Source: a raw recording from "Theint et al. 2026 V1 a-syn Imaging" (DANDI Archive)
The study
Lewy body dementias involve alpha-synuclein aggregates in cortical neurons and impaired visual perception. Thy1-jRGECO1a mice were injected in primary visual cortex (V1) with alpha-synuclein pre-formed fibrils, which seed aggregates, or a control solution, then imaged awake through a cranial window over the following months.

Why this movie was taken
It is one of many recordings made to compare spontaneous and visually evoked activity; nobody chose it for its content. Mouse 342, awake and head-fixed, 4 months after injection (which injection is not stated), V1 upper layers, 59 µm deep. Left: two-photon jRGECO1a fluorescence, brighter when neurons and their processes fire; it does not report aggregates. Right: same field, dF/F against each pixel's 30th percentile in this clip, black 0% to white +66%; faint flickering grain is photon noise. By protocol, gratings in one of 8 directions drift for 1 s, with 3 s of gray screen between; onsets and directions are not in the file. The clip runs 0 to 59.6 s, 150 frames, each averaging 4 raw frames (10 Hz), so 0.4 s apart; pixels 1.1 µm. Frames were rigidly aligned and smoothed; motion in depth remains, bleaching is uncorrected, and the view may be rotated or mirrored.

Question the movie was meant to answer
Which cells or processes, if any, change in brightness while gratings are shown, when, and how strongly?

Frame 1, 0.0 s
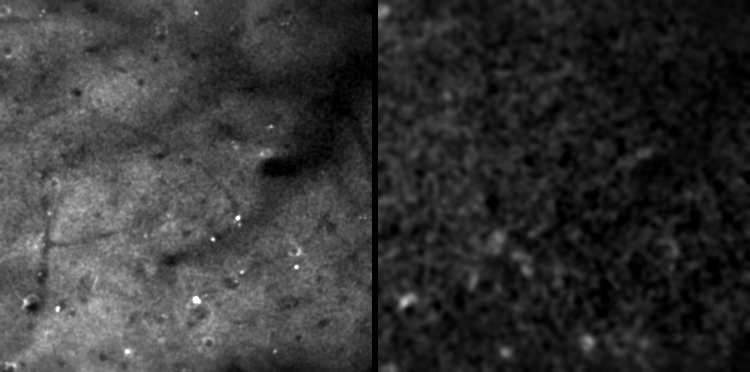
The tissue is superficial visual cortex, where a dense felt of dendrites and axons carries the calcium indicator. At 59 µm this is probably layer 1 or its border with layer 2, so most of the diffuse glow should come from apical tufts of deeper pyramidal cells and from axons that contact them. Scattered small rings look like cell bodies or large processes with a dim centre, as expected where the indicator is kept out of the nucleus. Blood carries no indicator, so a branching vessel and a broad vessel or its shadow appear dark. The compact bright dots may be indicator held in lysosomes, as reported for jRGECO1a [PMC4846379]; they are not evidence of aggregates.

When neurons fire, calcium enters and jRGECO1a brightens; in anesthetized Thy1-jRGECO1a mice its signal then halves within about 0.1-0.2 s [PMC6181368]. Drifting gratings should recruit direction-tuned cells and their inputs, on top of spontaneous and arousal-linked activity.

At the start the neuropil is already raised across the field, about 7% above its baseline for this clip. A crescent-shaped structure beside the lower-left vessel is up by nearly 40%, a ring near the bottom edge by about 30%, and neuropil patches near the vessel's side branch more weakly. This could be the tail or the middle of a shared response, but its onset lies outside the view.

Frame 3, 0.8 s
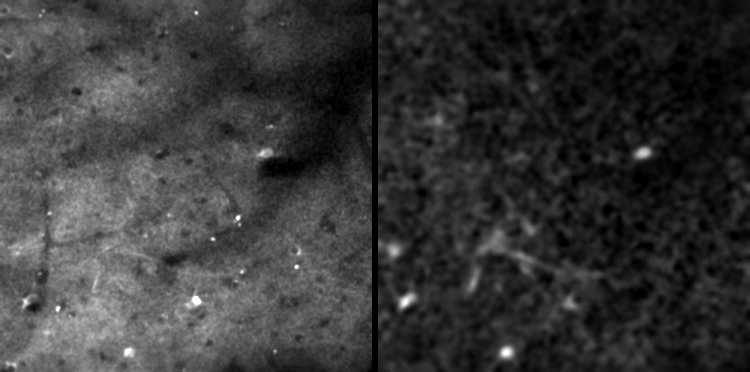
A branched dendritic process beside the vessel's side branch fills with calcium, probably the apical tuft of one pyramidal neuron. The patches noted there at the start now look like parts of it: by 0.4 s they join into short segments, and by 0.8 s a thin limb runs well beyond them. Calcium entering several branches together is what back-propagating spikes, a dendritic spike or strong shared input can cause.

The structure beside the lower-left vessel climbs at the same time, to about 50%, and compact structures near the bottom edge and beside the broad dark vessel flare to about 55% and 44%. A ring near the bottom edge fades. Vessels and dark cell shadows keep their contrast throughout, so a large shift in depth is not needed to explain these changes, although a micron or so of movement could still alter the thinnest branches.

The neuropil is raised across the whole field, reaching about 8% above baseline at 0.8 s. The arbor and the compact cells therefore rise on top of a broad, weak activation, which could be a visual or an arousal response.

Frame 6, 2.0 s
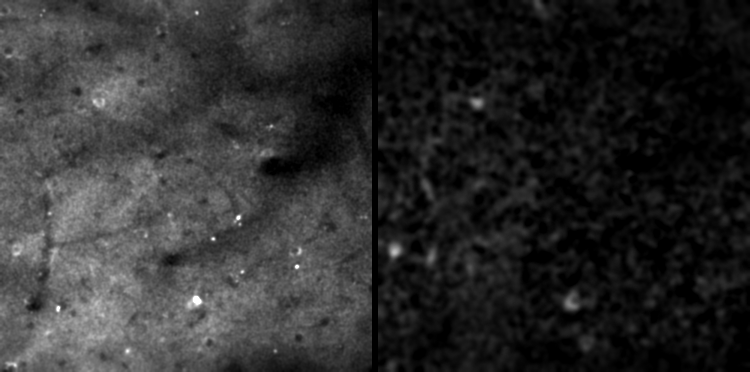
A cell body in the upper-left neuropil, seen as a bright rim around a dim, probably nuclear, centre, fires a brief burst. It is faint at 1.2 s, peaks near 60% at 1.6 s and is down by half at 2.0 s. That fits spike-driven calcium entry followed by clearance. Vessels and dark cell shadows keep the same contrast, so a focus shift explains it poorly.

The branched process fades by degrees: its long limb weakens at 1.2 s, and only a faint hub remains by 1.6 s. A bright cell at the lower-left corner and the thin process running from it flare together at 1.2 s, to about the top of the dF/F scale. The cell loses over half its signal in the next 0.4 s while the process becomes hard to see. With an indicator that halves in 0.1-0.2 s, such a drop is what calcium clearance after one short burst would give.

The left-edge ring holds at nearly 50% until 1.6 s and starts to fall by 2.0 s. The neuropil also settles, from about 8% above baseline at 0.8 s to 3% at 2.0 s, so the broad activation at the start is ending while individual cells fire on their own schedules.

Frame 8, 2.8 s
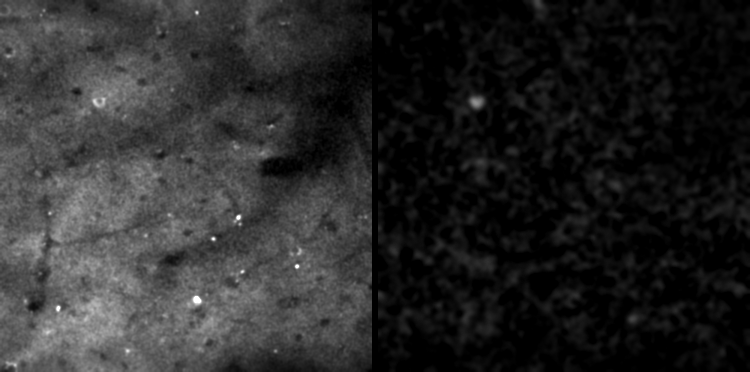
The upper-left cell probably fires a second burst: its rim falls to near baseline at 2.4 s, then brightens again by 2.8 s to about its 2.0 s level. Calcium clears from jRGECO1a quickly enough for separate bursts 0.8 s apart to show as separate peaks. The vessels and dark cell shadows show no consistent change in contrast over this time, so blinking caused by movement through focus is the less likely reading.

The left-edge ring continues a smooth decline, from nearly 50% at 1.6 s to about 20% at 2.4 s and 10% at 2.8 s. The rim beside the brightest lower body falls in the same way, while the bright body itself stays constant. A graded fall lasting more than a second looks like calcium returning to rest as firing dies away. Both outlines are then lost from the raw fluorescence too, because jRGECO1a is dim in a resting cell and the surrounding neuropil is about as bright.

The neuropil has dropped back to about 1% above baseline. The shared activation seen at 0.8 s lasted no more than about 2 s.

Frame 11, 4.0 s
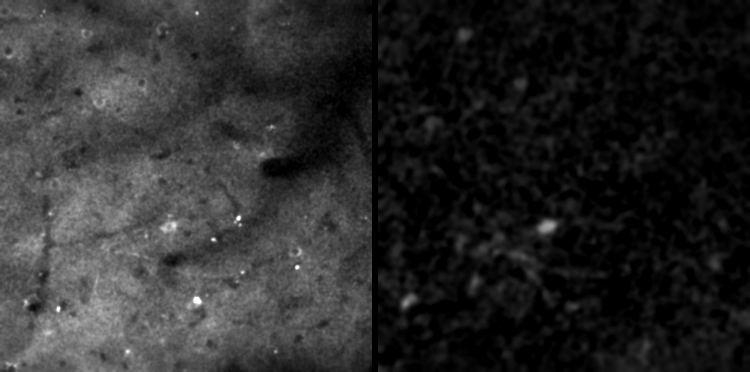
A cell body in the middle of the field, just past the end of the thin vessel's side branch, begins to fire. It is near baseline at 3.2 s, brightens by 3.6 s to about 27% and is slightly brighter still at 4.0 s, as calcium building up over several spikes would look.

The upper-left cell does the opposite: it holds its level at 3.2 s, peaks at about 43% at 3.6 s, then drops to near 10% by 4.0 s. Such a fall within 0.4 s is compatible with jRGECO1a, which halves in 0.1-0.2 s in visual cortex of Thy1-jRGECO1a mice [PMC6181368], so the burst has simply ended. A patch beside the brightest lower body appears only at 3.6 s.

At 4.0 s the branched dendrite below the side branch lights again, with the structure beside the lower-left vessel. Both were active at 0.0-0.8 s and quiet in between, so one stimulus period of 4 s separates the two bouts. The vessels and dark cell shadows look the same as before, which makes renewed calcium entry likelier than a returning focal plane. Neuropil has barely begun to rise.

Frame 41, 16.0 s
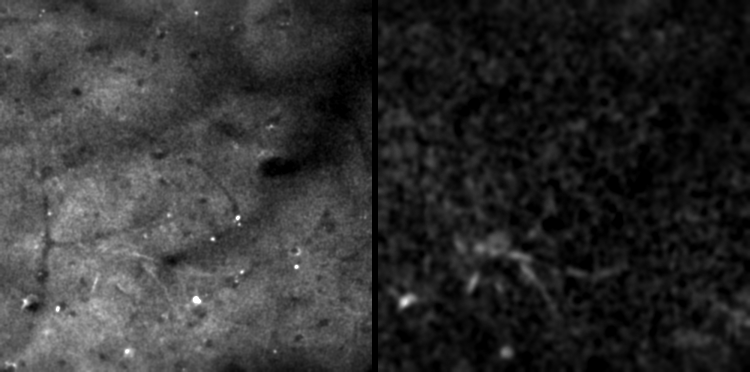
The arbor, the structure beside the lower-left vessel and the neuropil now share a 4 s rhythm that matches the stimulus cycle. The arbor, with much the same limbs meeting at a rounded hub, and the vessel-side structure light at 4.0-4.8, 8.0-8.8 and 12.0-12.8 s, stay near baseline between, and return at 16.0 s. The neuropil lifts to about 5% above baseline in each of these bouts, and by 8 points between 15.2 and 16.0 s. Grating-driven input to superficial dendrites is the natural explanation, though onsets are unknown. Vessels and dark cell shadows hold their contrast, so movement in depth is probably a minor contributor.

Other cells fire between the bouts. The upper-left cell bursts at 5.2-7.2 s to about 60%. The mid-field cell, a cell near the top edge and an upper-left ring are active together at about 5.2-6.4 and 9.2-11.2 s; the mid-field cell and ring fire again from 13.6 to 14.0 s, fade by 14.4 s and are quiet by 15.2 s. They tend to fire once the arbor has faded, so they may respond late or to grating offset. Alternatively, they follow a slower spontaneous rhythm.

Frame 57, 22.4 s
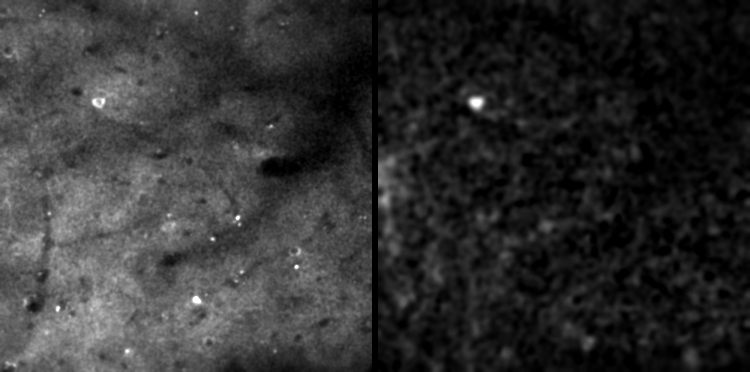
The upper-left cell fires in two bouts. It rises at 20.4 s to about 40%, fades by 20.8 s, then climbs from 22.0 to 22.4 s to near the top of the dF/F scale, with a bright rim around a dim, probably nuclear, centre. It had been silent from about 10 to 19.6 s, and a silent jRGECO1a-filled cell is nearly as dim as its surroundings, so its missing outline at 16.0 s does not require a change of depth. The vessel's side branch is as distinct at 22.4 s as before.

The mid-field cell, a second upper-left ring and the cell near the top edge fire together at 17.2-18.8 s, peaking at about 45-62%, again after the arbor has faded. The mid-field cell is active once more at 21.6-22.0 s. The arbor and the lower-left vessel-side structure return together at 20.0-20.8 s, keeping the 4 s rhythm.

At 22.4 s neuropil lifts by about 7 points within one frame, roughly twice as much along the left edge. This falls between two expected beats of the 4 s rhythm, so it is more likely spontaneous or arousal-linked than another grating response.

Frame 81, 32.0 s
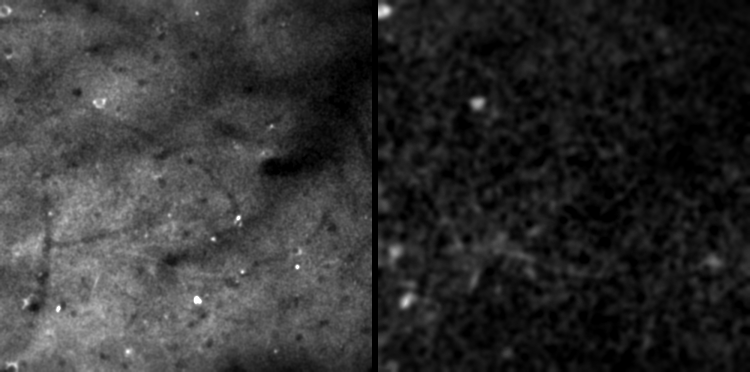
The upper-left cell fires a burst of spikes. It is near baseline until 30.8 s, jumps to the top of the dF/F scale by 31.2 s, stays there at 31.6 s, and is down to about half at 32.0 s.

Before this a compact structure near the bottom edge shows one of the longest events so far: it stays well above baseline from 24.4 to 28.0 s, near the top of the scale from 25.6 s to 26.8 s, as sustained firing would look. The lower-left vessel-side structure and the left-edge ring flicker irregularly from 22.8 to 26.0 s, so firing there is not purely rhythmic.

The arbor keeps the 4 s rhythm at 24.0-24.8, 28.0-28.8 and 32.0 s. At 28.4 s its limbs and hub reach their brightest so far, about 30%. Grating-locked dendritic calcium explains this well; movement locked to the stimulus could add to it.

Neuropil follows the same beat. At 28.4 s it reaches 10% above baseline, then falls to 7% below by 29.2 s, and is 5% above again at 32.0 s. Vessels and dark cell shadows keep their contrast through this swing, so a shared burst of activity followed by a quiet pause is likelier than movement alone.

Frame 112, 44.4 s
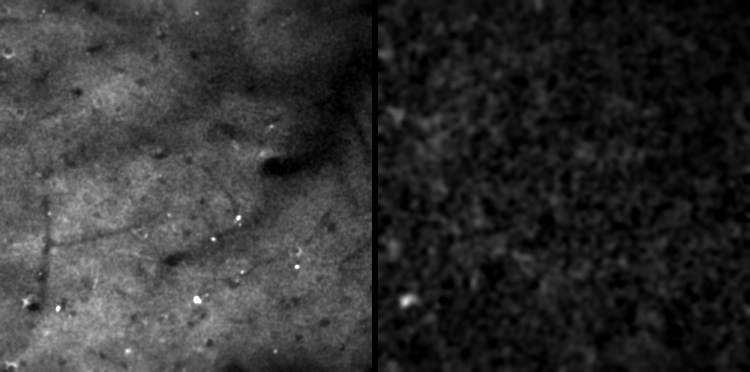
A cell at the far lower-left corner produces the strongest sustained event so far: it stays at or near the top of the dF/F scale from 33.6 to 36.0 s and fades by 36.8 s, while a long thin process leading from it brightens too. Prolonged firing carrying calcium into an attached dendrite fits this. It fires again at 42.8-44.0 s.

The arbor and the lower-left vessel-side structure keep the 4 s rhythm at 32.0-32.8, 36.0-36.8, 40.0-40.8 and, more weakly for the arbor, 44.0-44.8 s. A separate bright spot with a descending limb joins at 36.8 and 40.0-40.8 s but not at every bout. The neuropil lifts on the same beat, to about 8, 6, 3 and 5% above baseline, with dips between. A reliable population response to the stimulus cycle is therefore supported, although onsets are unknown.

The mid-field cell fires at 34.0-34.8 and 38.0-38.4 s and weakly at 41.2-41.6 s, mostly between bouts. The upper-left cell is active at 36.0-36.4, 41.2 and 42.4 s, and back near baseline at 42.8 s. That quick drop is within the speed of jRGECO1a; the slower fall after 31.6 s implies continued spiking then.

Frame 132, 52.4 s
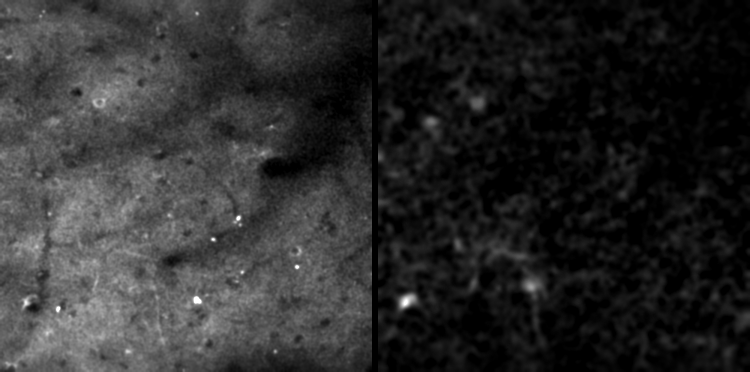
The arbor keeps to its 4 s rhythm: limbs light at 48.0-48.8 s, are gone by 49.6 s, and return at 52.0 s with the vessel-side structure. The neuropil again moves with it, from about 3% below baseline at 47.2 s to 4% above at 48.8 s, and from 2% below to 3% above between 51.6 and 52.4 s. This supports a shared response locked to the stimulus cycle, with onsets unknown.

The pattern of limbs is largely preserved, but from 52.0 to 52.4 s a bright spot near one limb's end strengthens and a process descending from it stands out. This spot is not the arbor's hub, and it is absent from most bouts, so it may belong to another neuron or to a branch that needs extra drive. The side branch and other vessels keep their contrast, which argues against the focal plane sweeping through the tuft.

Other cells fire independently. The upper-left cell is active at 44.8-45.2 s and begins to rise again at 52.0-52.4 s, a compact structure beside the broad dark vessel flares at 46.0-46.4 s, and the mid-field cell brightens to about 34% at 49.2 s. From 50.0 to 51.2 s the arbor and the vessel-side structure are quiet.

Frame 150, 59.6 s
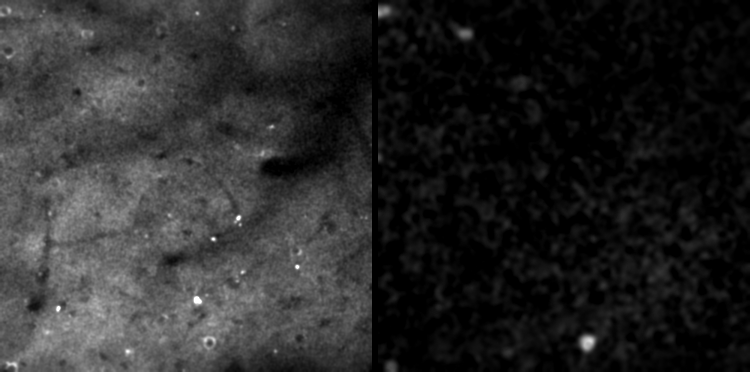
The upper-left cell fires once more, peaking at about 56% at 53.2 s, together with a neighbouring cell toward the left edge. At 54.0 s the bright spot with its descending process lights alone, while the arbor is dark, so it is probably a separate neuron or at least a separately driven branch.

The arbor lights again around 55.2-56.4 s with the lower-left vessel-side structure, both more weakly than on most earlier bouts, keeping the roughly 4 s rhythm. It is absent by 56.8 s, when the mid-field cell and an upper-left ring fire. The mid-field cell fades first and the ring by 57.6 s, as a separate thin process appears briefly. Cells following the arbor by about a second may be late or offset responses to the same stimulus.

The corner cell bursts again at 58.4-59.2 s. At 59.6 s a cell near the bottom edge brightens to nearly 50% around a dim, probably nuclear, centre, having been barely raised at 59.2 s. Spikes raising calcium in its cytoplasm fit well, since vessels and dark cell shadows look unchanged, but the clip ends before any decay can be judged.

Neuropil stays about 2-4% above baseline from 55.2 to 57.6 s, then drops by 58.0 s.

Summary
Spikes and dendritic events let calcium into neurons and brighten jRGECO1a. Two kinds of activity run together in these upper layers of V1. The first is rhythmic: a dendritic arbor and a structure beside the lower-left vessel brighten on all 15 of the 4 s cycles in the clip, typically for about 1 s, and the neuropil across the whole field tends to lift with them, by about 3% on average and up to 10% (28.4 s). The second is sparse and irregular: single cells fire bursts, among them the upper-left cell (5.2-7.2, 22.4, 31.2-32.8 and 53.2 s), the corner cell with its long process (33.6-36.4 s), a compact structure near the bottom edge (24.4-28.0 s), the mid-field cell (best at 5.6, 10.8, 17.6 and 34.4 s) and the bottom-edge cell (33.6 and 59.6 s).

Vessels and dark cell shadows hold their contrast to within a few percent and show no comparable rhythm, so movement through focus is unlikely to be the main cause, although a micron or so could still modulate the thinnest dendrites. Cells that vanish from the raw image are mostly at rest, when jRGECO1a is dim. The field declines by about 2% over the minute, through bleaching or reduced activity.

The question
Largely answered, except for onset. The arbor (about 15-30%), the structure beside the lower-left vessel (25-60%) and the neuropil (about 3%) brighten in step with the 4 s stimulus cycle. The same field-wide 4 s rhythm occurs in three other grating recordings, one of them deeper in this mouse, and is not detected in a recording of this mouse before a black screen. The rhythm therefore almost certainly follows the stimulus. Without onset times it cannot be assigned to the grating rather than the gray screen, and a startle or arousal response to each trial would look similar. An upper-left ring, and less clearly the mid-field cell, tend to fire later in the cycle. The main upper-left, corner and bottom-edge cells show no 4 s rhythm. Direction tuning cannot be judged, and the movie does not show which injection was given.

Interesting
1. The arbor and vessel-side structure respond on every cycle, although grating direction should vary. A sharply direction-tuned neuron should skip some cycles, so this suggests an untuned response to each stimulus or an arousal input shared with the neuropil. In mouse layer 2/3, neuropil responses to gratings are more reliable than those of neighbouring cells [PMC5519560]. Confidence in the rhythm is high, in its cause moderate. Onset times and directions, pupil and body video, and a calcium-independent second fluorophore would separate these.

2. The upper-left ring fires in only 5 of 15 cycles, always 0.8-3.2 s after the arbor's bout begins. It could be direction-tuned and respond late or to grating offset. Confidence is low to moderate. Averaging many trials by direction would test it.

3. A bright spot with a descending process joins the arbor at 36.8, 40.0 and 52.4 s but lights alone at 54.0 s. It is probably a second neuron or a separately driven branch. Confidence is moderate. Imaging the arbor in three dimensions, with a structural label, would decide.

